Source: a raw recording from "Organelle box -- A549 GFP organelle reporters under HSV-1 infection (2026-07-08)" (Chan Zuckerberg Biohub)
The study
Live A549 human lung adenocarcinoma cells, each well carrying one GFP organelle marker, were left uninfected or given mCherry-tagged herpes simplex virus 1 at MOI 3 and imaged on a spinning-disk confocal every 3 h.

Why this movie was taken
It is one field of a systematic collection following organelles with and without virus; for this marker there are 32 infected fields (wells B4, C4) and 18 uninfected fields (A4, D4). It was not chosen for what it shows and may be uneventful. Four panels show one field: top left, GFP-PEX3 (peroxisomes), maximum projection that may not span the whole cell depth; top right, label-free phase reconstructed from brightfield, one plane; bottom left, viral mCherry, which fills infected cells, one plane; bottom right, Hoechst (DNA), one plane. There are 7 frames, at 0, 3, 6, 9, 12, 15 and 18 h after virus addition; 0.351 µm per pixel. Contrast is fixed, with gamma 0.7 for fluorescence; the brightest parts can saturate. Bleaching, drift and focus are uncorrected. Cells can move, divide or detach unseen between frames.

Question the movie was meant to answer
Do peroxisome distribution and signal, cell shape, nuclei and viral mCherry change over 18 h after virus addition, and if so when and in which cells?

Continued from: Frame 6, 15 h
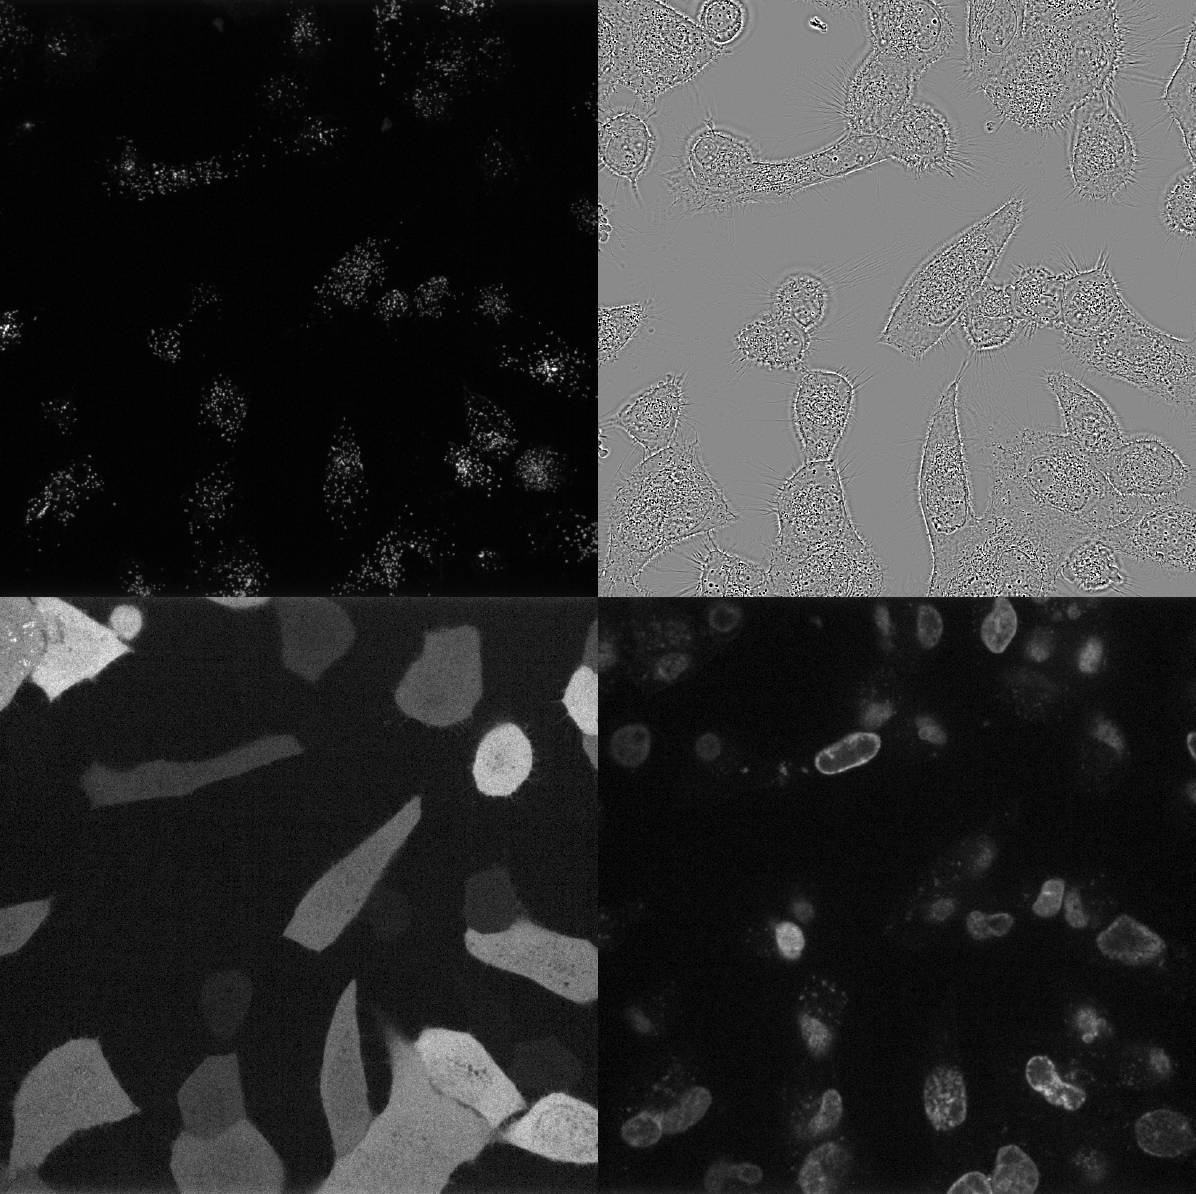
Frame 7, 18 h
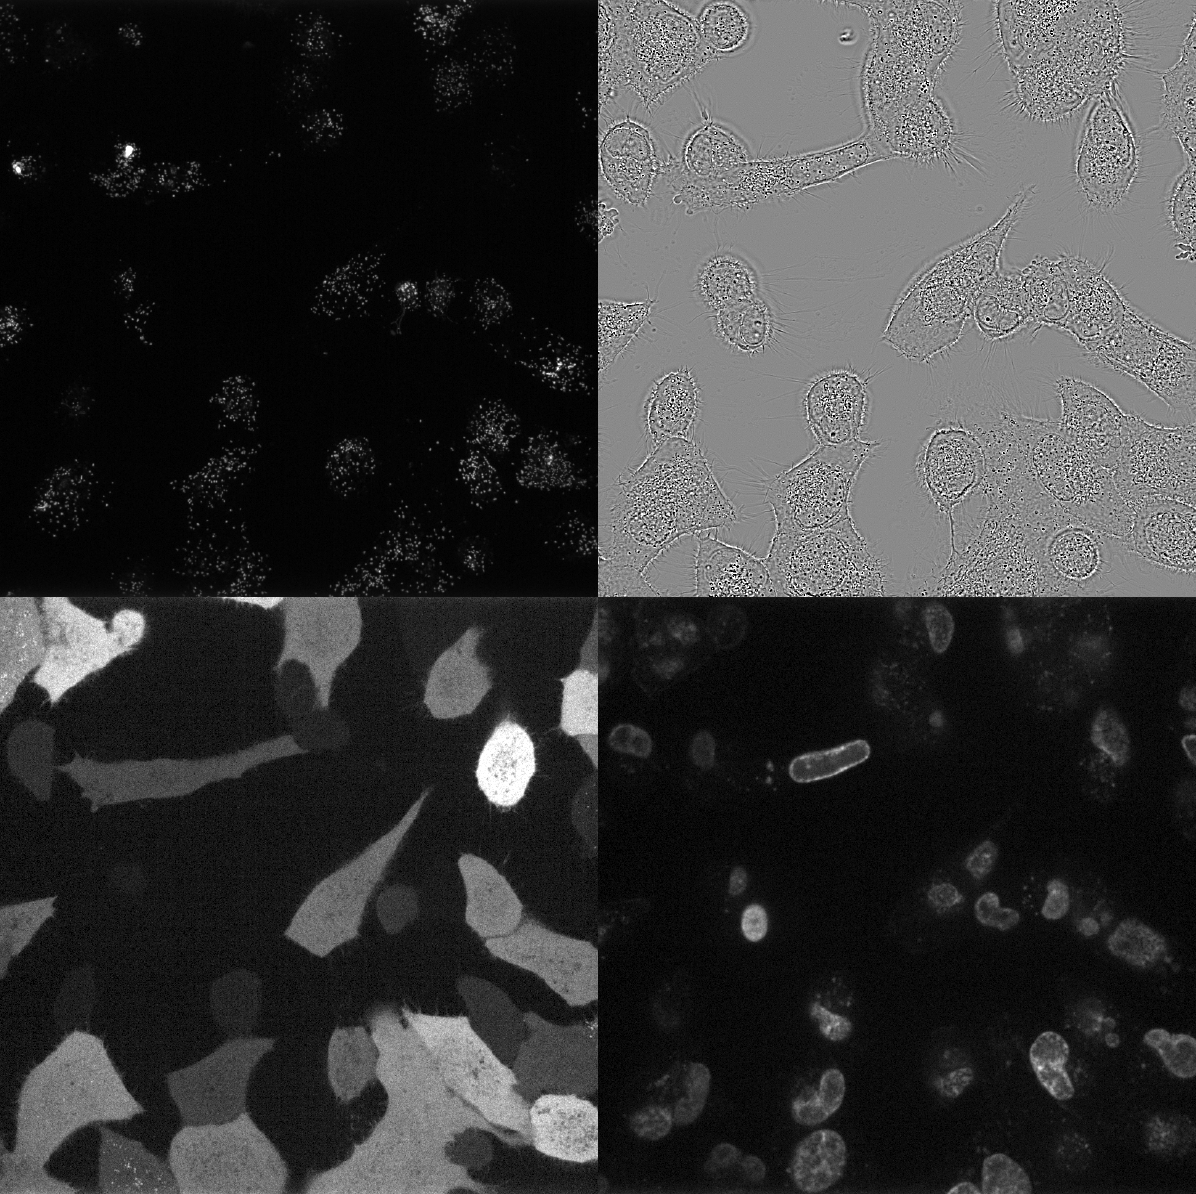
Viral expression now reaches nearly all of the culture, at very unequal levels. The cell above the right-edge strap has risen steeply from dim to bright, while the oval cell is near saturation and has small mCherry-excluding spots, probably vacuoles or other organelles. Retained mCherry argues against widespread membrane rupture.

Contraction still crosses reporter status: the positive lower spindle has rounded on a thin tether, and two almost mCherry-negative cells, already touching at 15 h, have both rounded into a compact pair. One of them keeps a small, dense, smooth nucleus that has not fragmented, so it may be dying or simply compacted. The lower spindle's nucleus is dimmer, perhaps because rounding lifted it out of focus. The long strap's Hoechst rim persists around a dark interior, about twice as bright as that interior, as expected if chromatin stays displaced by replication compartments.

Peroxisomes mostly remain dispersed puncta. The four cells brightest in mCherry, including the oval cell, have very little GFP-PEX3, but across the remaining cells peroxisome signal does not follow reporter. Two rounded cells at left have regained tight, bright foci, one faintly positive and the other apparently negative. These are no brighter than ordinary juxtanuclear clusters at 0 h, so regrouped peroxisomes explain them as well as PEX3 aggregates. They show that the general weakening of clusters is not irreversible in every cell.

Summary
HSV-1 must express its genes in the nucleus before mCherry can accumulate, and the cells contract and respond over the same hours. At 0–3 h these A549 cells were spread and motile, one cell completed mitosis, and GFP-PEX3 peroxisomes were discrete and mostly juxtanuclear. By 6 h many cells were drawing in on retraction fibres and a few blebbed, with only a trace of mCherry in one cell. Reporter was clear in four cells at 9 h, in about 18 at 12 h, and in nearly all by 18 h, at very unequal levels. Meanwhile the layer broke into rounded, tapered and tethered cells. Chromatin was first displaced around dark compartments at 9 h, and formed strong rims at 15–18 h, which fits viral replication compartments. Peroxisome signal fell mainly after 9 h and bright clusters gave way to dispersed, dimmer puncta. mCherry retention argues against widespread membrane rupture.

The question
Largely answered for the culture, less so for single cells. Viral mCherry rises from a trace at 6 h, with staggered onset. Cell shape changes from 6 h, often before reporter; three uninfected fields instead closed their gaps throughout, and two further infected fields contracted similarly, so contraction is associated with infection, though stress in still-uninfected neighbours is possible. Nuclei show dark compartments from 9 h and rims 1.5–2.3 times the interior at 15–18 h; rims above 1.7 were absent from uninfected fields. Hoechst dims in uninfected cells too, so dimming alone is not viral. Total GFP-PEX3 falls by about half by 18 h in three infected fields but not in uninfected ones. Detectable puncta fall about a third from 9 h here, while uninfected puncta rise with cell number. Each punctum also dims in uninfected fields (by about 30%, versus 44% here), so part of that is shared bleaching or dilution. Rounding and incomplete depth prevent equating the drop with peroxisome destruction, and GFP does not simply follow mCherry from cell to cell. Few wells were compared.

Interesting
1. The four cells brightest in mCherry have very little GFP-PEX3 at 18 h; the oval cell loses about 95% and a bright corner cell about 90% of the signal they had at 12 h, while other bright cells keep puncta. Viral host shutoff or peroxisome loss could explain this; so could focus and rounding. Confidence is moderate for the loss, low for cause. Track GFP per cell in full stacks, stain PMP70 and catalase, and compare a vhs-deficient virus.

2. Chromatin takes different forms among positive cells: a sharp rim in the strap cell (15–18 h) and coarse patches in the lower spindle (15 h), while one nucleus shows dark compartments at 9 h without detectable mCherry. These may be different replication stages, poorly reported by mCherry. Confidence is moderate for the difference, low for staging. Stain ICP8 and image stacks, with and without a viral polymerase inhibitor.

3. A cell that blebbed at 6 h keeps a bright nucleus that shrinks from about 157 to 80–90 µm² by 12–18 h, without mCherry or fragmentation. It could be abortive infection, early apoptosis or compaction from rounding. The shrinkage is clear; its cause is uncertain. Test cleaved caspase-3 and ICP4 in the same cell, and uninfected rounded cells.

